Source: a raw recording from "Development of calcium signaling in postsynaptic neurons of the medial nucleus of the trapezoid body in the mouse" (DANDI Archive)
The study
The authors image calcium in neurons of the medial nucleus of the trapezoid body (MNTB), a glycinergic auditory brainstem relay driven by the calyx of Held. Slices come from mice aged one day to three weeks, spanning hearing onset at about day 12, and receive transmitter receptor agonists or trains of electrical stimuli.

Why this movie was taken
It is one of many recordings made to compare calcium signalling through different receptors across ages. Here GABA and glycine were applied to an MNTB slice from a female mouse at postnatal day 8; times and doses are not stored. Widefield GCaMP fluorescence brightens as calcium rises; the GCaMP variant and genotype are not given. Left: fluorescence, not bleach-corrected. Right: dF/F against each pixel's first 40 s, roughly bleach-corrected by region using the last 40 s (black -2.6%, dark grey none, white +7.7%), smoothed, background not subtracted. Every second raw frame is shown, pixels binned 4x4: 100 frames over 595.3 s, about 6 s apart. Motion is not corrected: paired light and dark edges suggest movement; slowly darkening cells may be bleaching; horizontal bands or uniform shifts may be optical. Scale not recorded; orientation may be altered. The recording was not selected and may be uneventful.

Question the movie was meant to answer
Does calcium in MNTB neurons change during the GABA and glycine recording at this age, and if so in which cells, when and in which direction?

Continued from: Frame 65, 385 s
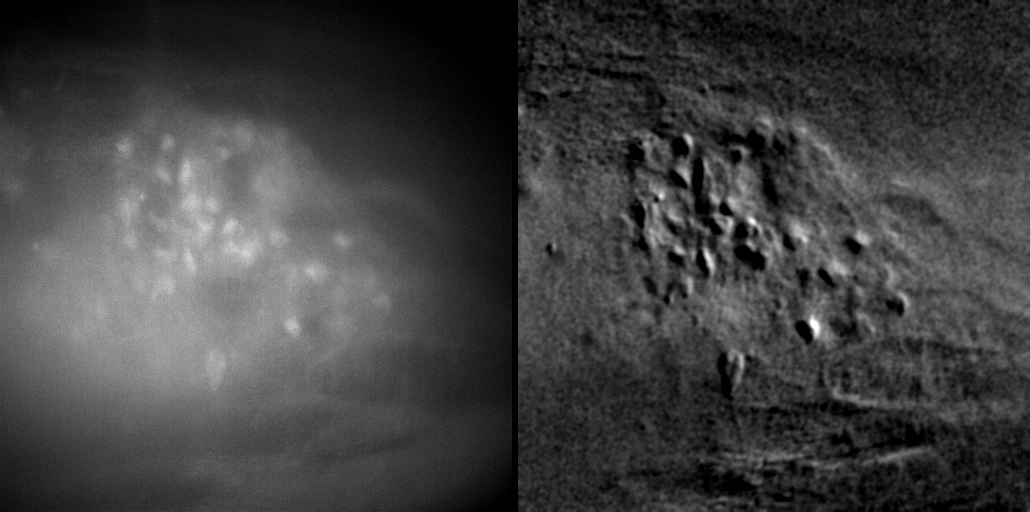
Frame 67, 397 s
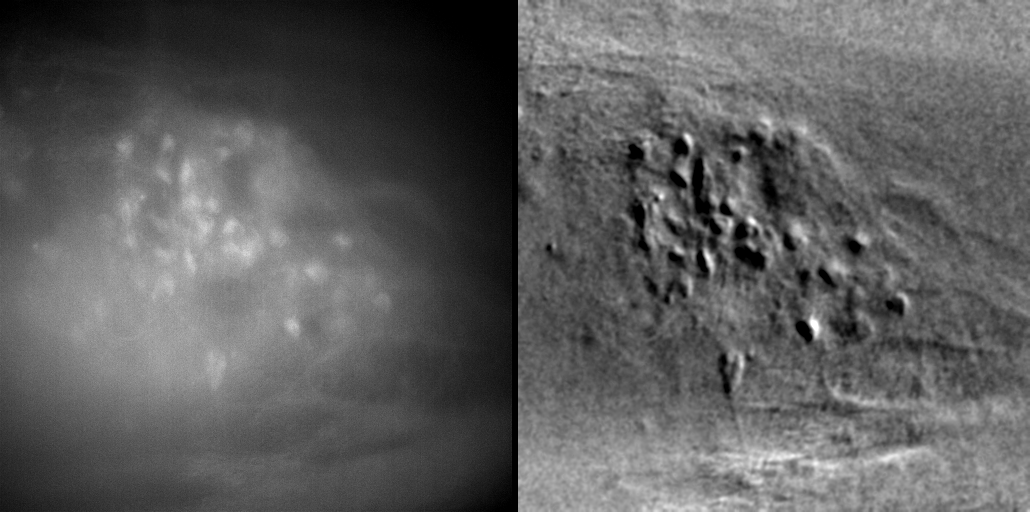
The MNTB neurons show no convincing calcium response from 385 to 397 s. The isolated neuron near the nucleus's lower margin keeps its dark and light flanks. The two adjoining central somata stay dark but do not deepen over these 12 s. They are only the most obvious of many: followed through the creep, bright somata across the nucleus are all dimmer against the haze than at the start, and none changes abruptly here. Nothing therefore marks the arrival of an inhibition, while shared bleaching, with some creep and defocus, remains the likelier cause.

The tissue above and below the nucleus stays dark at 391 s, then brightens abruptly by 397 s, while the somata barely change. The tapered structure's dark flank narrows at the same moment, supporting the earlier view that its deepening was optical. The lighter soma-poor patch beneath the central cluster does not grow and stands out less because the tissue farther below brightens with the optical band, so this interval adds no support for a neuropil calcium rise.

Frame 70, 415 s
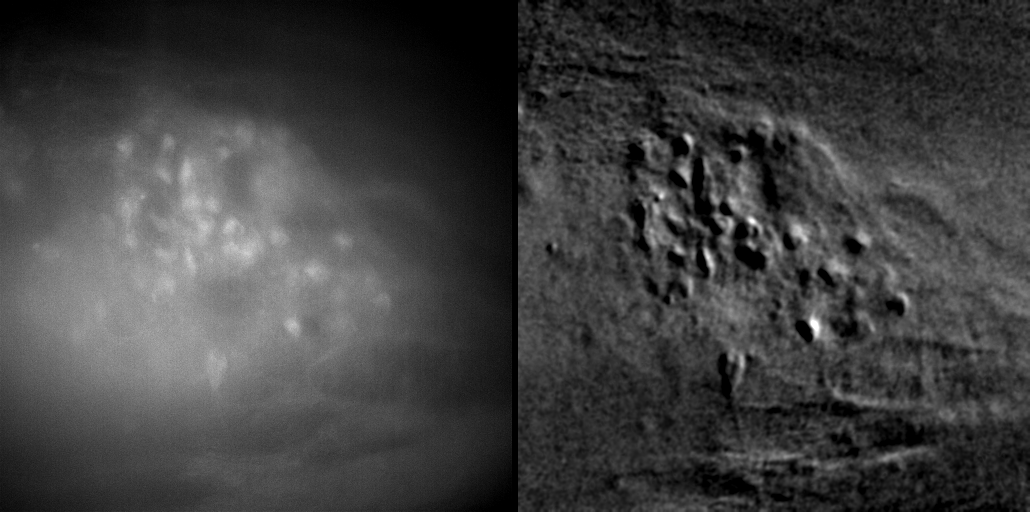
The MNTB neurons show no convincing calcium response from 397 to 415 s. No soma rises or falls as a whole cell, and the isolated neuron near the nucleus's lower margin keeps its dark and light flanks nearly unchanged, although the slice is still creeping by about 1% of a soma width in this time. The two adjoining dark central somata neither deepen clearly nor recover, giving no sign of an inhibition that begins or washes out here.

The tissue above and below the nucleus brightens slightly by 409 s, then darkens abruptly by 415 s. The loss runs straight across the field at much the same strength whatever the tissue's brightness, and is far smaller level with the nucleus. That pattern suits camera or illumination timing. Inhibition of MNTB neurons should instead favour the labelled cells.

The soma-poor patch beneath the central cluster stands out again at 415 s, partly because the tissue below it darkened. The patch itself only fades, a little more slowly than its neighbours, so it gives little evidence for neuropil calcium entry.

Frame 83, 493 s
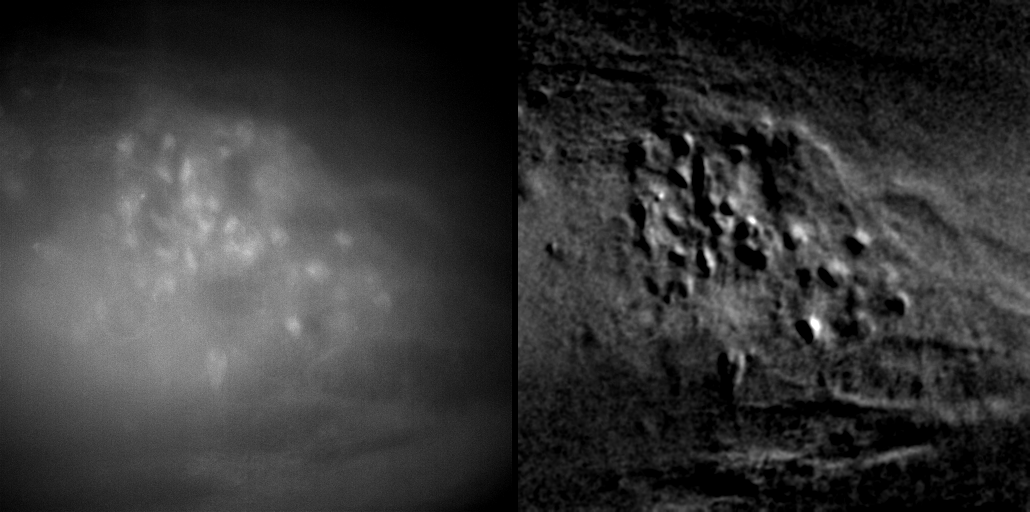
The MNTB neurons show no convincing calcium response from 415 to 493 s. No soma rises as a whole cell, and the isolated neuron near the nucleus's lower margin keeps its dark and light flanks as the slice creeps on by about 6% of a soma width. The two adjoining central somata stay dark, with no recovery that would suggest washout of an inhibition. Many clustered somata now look mostly dark. Followed through the creep they have lost about 30% of their starting contrast against the haze, at much the same gradual pace as before, which bleaching and slight defocus could cause without a calcium fall.

The soma-poor patch beneath the central cluster remains faintly lighter even at 427 and 457 s, when its surroundings brighten. Its own fluorescence keeps falling, slightly more slowly than that of the tissue beside it, so imperfect bleach correction is likelier than a slow neuropil calcium rise.

The tissue outside the nucleus darkens, lightens, then darkens strongly by 469 s and stays dark to 493 s; these swings remain probably optical.

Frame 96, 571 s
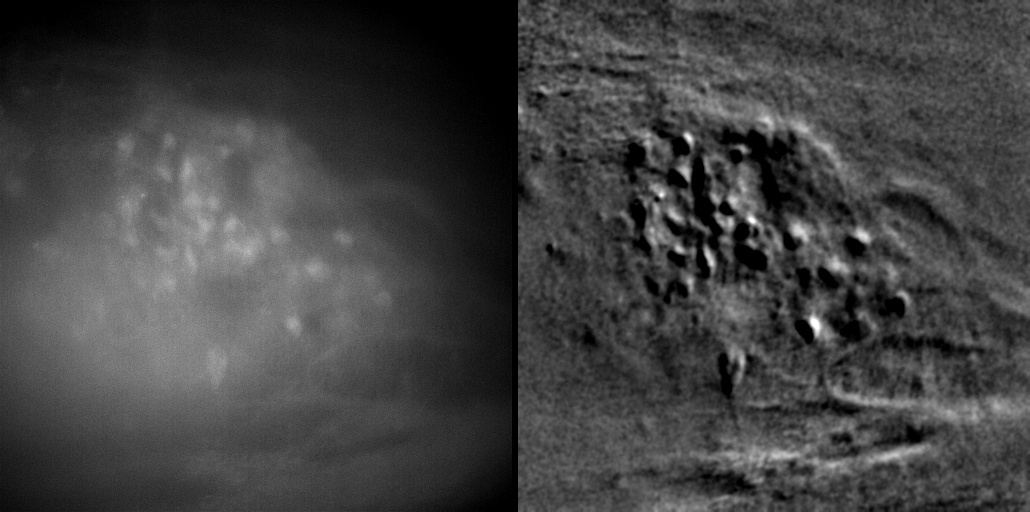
The MNTB neurons show no convincing calcium response from 493 to 571 s. No soma rises as a whole cell, and the isolated neuron near the nucleus's lower margin keeps its dark and light flanks while the slice creeps about 5% of a soma width farther. The dark clustered somata do not recover. Followed through the creep, they and their neighbours go on losing contrast slowly, with no change of pace. An inhibition washing out should let calcium climb back, so this steady loss fits bleached or slightly defocused cells better, though a small, lasting fall cannot be excluded. The bleach correction, tied to the last 40 s, could also hide a slow calcium change shared across a region.

The sparsely labelled tissue is dark at 505 s, light by 529-547 s, dark at 559 s and lighter again at 571 s while the somata hold steady, so these swings are probably optical. Below the lateral nucleus, a looped border, perhaps of a fibre bundle, keeps a dark upper and a light lower edge, as displaced tissue would. The soma-poor patch stays faintly lighter without growing, giving no new support to neuropil calcium entry.

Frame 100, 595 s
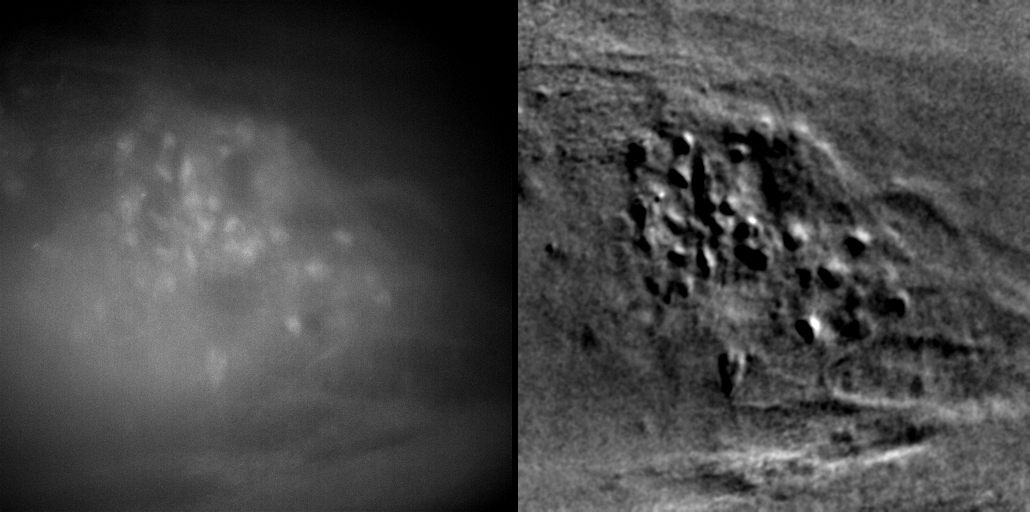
The MNTB neurons end the recording without a convincing calcium response. From 571 to 595 s no soma rises or falls as a whole cell, the isolated neuron near the nucleus's lower margin keeps its dark and light flanks, and the dark clustered somata neither recover nor clearly deepen. The sparsely labelled tissue outside the nucleus darkens and lightens on alternate frames while the somata hold steady, so this flicker is probably optical.

Across the movie, no soma followed through the creep brightens by as much as 1% of its local fluorescence relative to the tissue around it. Haze supplies most of that light, so 1% is roughly a tenth of a bright cell's own signal. There is thus no evidence that GABA or glycine depolarized these P8 neurons enough to drive strong calcium entry. Low internal chloride, shunting, or depolarization too weak to open calcium channels could each explain this, but so could agonist that never reached the cells. The somata have lost about a third of their contrast, gradually and without a recovery. Bleaching with slight defocus explains this best, and creep adds the dark flanks; a small calcium fall, or a weak or brief rise, cannot be excluded.

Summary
MNTB principal neurons turn excitation from the calyx of Held into glycinergic inhibition, and they receive GABA and glycine themselves. Chloride gradients decide whether these transmitters depolarize the cells, possibly admitting calcium, or inhibit them. In a mouse brainstem breathing centre the switch falls at P2-P4 (PMC4585146), but its timing varies between brain regions, so at P8 either is possible here.

From 0 to 595 s, no soma shows a convincing whole-cell calcium rise. The slice creeps throughout, ending about 40% of a soma width from its start, and this draws paired dark and light flanks on somata and fibres alike. At 301 s the whole nucleus jumps about half a soma width, then returns by 307 s to within about 8% of a soma width, with no calcium response following. All bright somata fade gradually against the haze, losing about a third of their contrast without recovery. A drop of up to 1% at 186-192 s affects somata and tissue near the edge of the field together, so it is probably excitation light. Brightness swings in sparsely labelled tissue run straight across the field and reverse within frames; they are probably optical.

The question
The movie answers partly. It argues against a strong, sustained rise in the somata: followed through the creep, none brightens by 1% of its local fluorescence relative to surrounding tissue, roughly a tenth of a bright cell's own light. The same measurement does find transients in a P2 GABA and glycine recording from another mouse. It does not settle whether calcium falls. The shared fade has no clear onset, and a similar loss occurs in a DHPG recording of what appears to be the same field in this mouse, so it is probably not specific to GABA or glycine. Weak or brief rises, small falls, and slow changes shared by cells and haze remain possible. Without application times or a positive control, the absence of a rise cannot be assigned to mature inhibition, shunting or failed drug delivery. The DHPG recording does not supply that control, because its main brightening is nearly uniform across labelled and unlabelled tissue.

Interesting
1. The neurons show no obvious spontaneous calcium transients, although bursts arising in the cochlea drive MNTB neurons before hearing onset in vivo (PMC8871368). Severed cochlear input could explain this. Confidence is moderate, because 6 s sampling misses brief events. Faster imaging with calyx stimulation would test both excitability and indicator function.

2. Bright somata lose about a third of their contrast against the surrounding haze by 595 s. Bleaching with slight defocus is likeliest; falling resting calcium or dye-diluting swelling is possible. Confidence is high for the loss, low for a biological cause. Motion-corrected volumes with a calcium-insensitive label and a vehicle control would separate these.

3. A tapered structure lies below the main cluster, with a thin line apparently continuing from it. It may be a displaced neuron, glial cell or fibre, and could respond differently from principal neurons. Confidence in its identity is low. Immunostaining for neuronal and glial markers, with dye filling, would identify it; targeted agonist puffs would test its response.

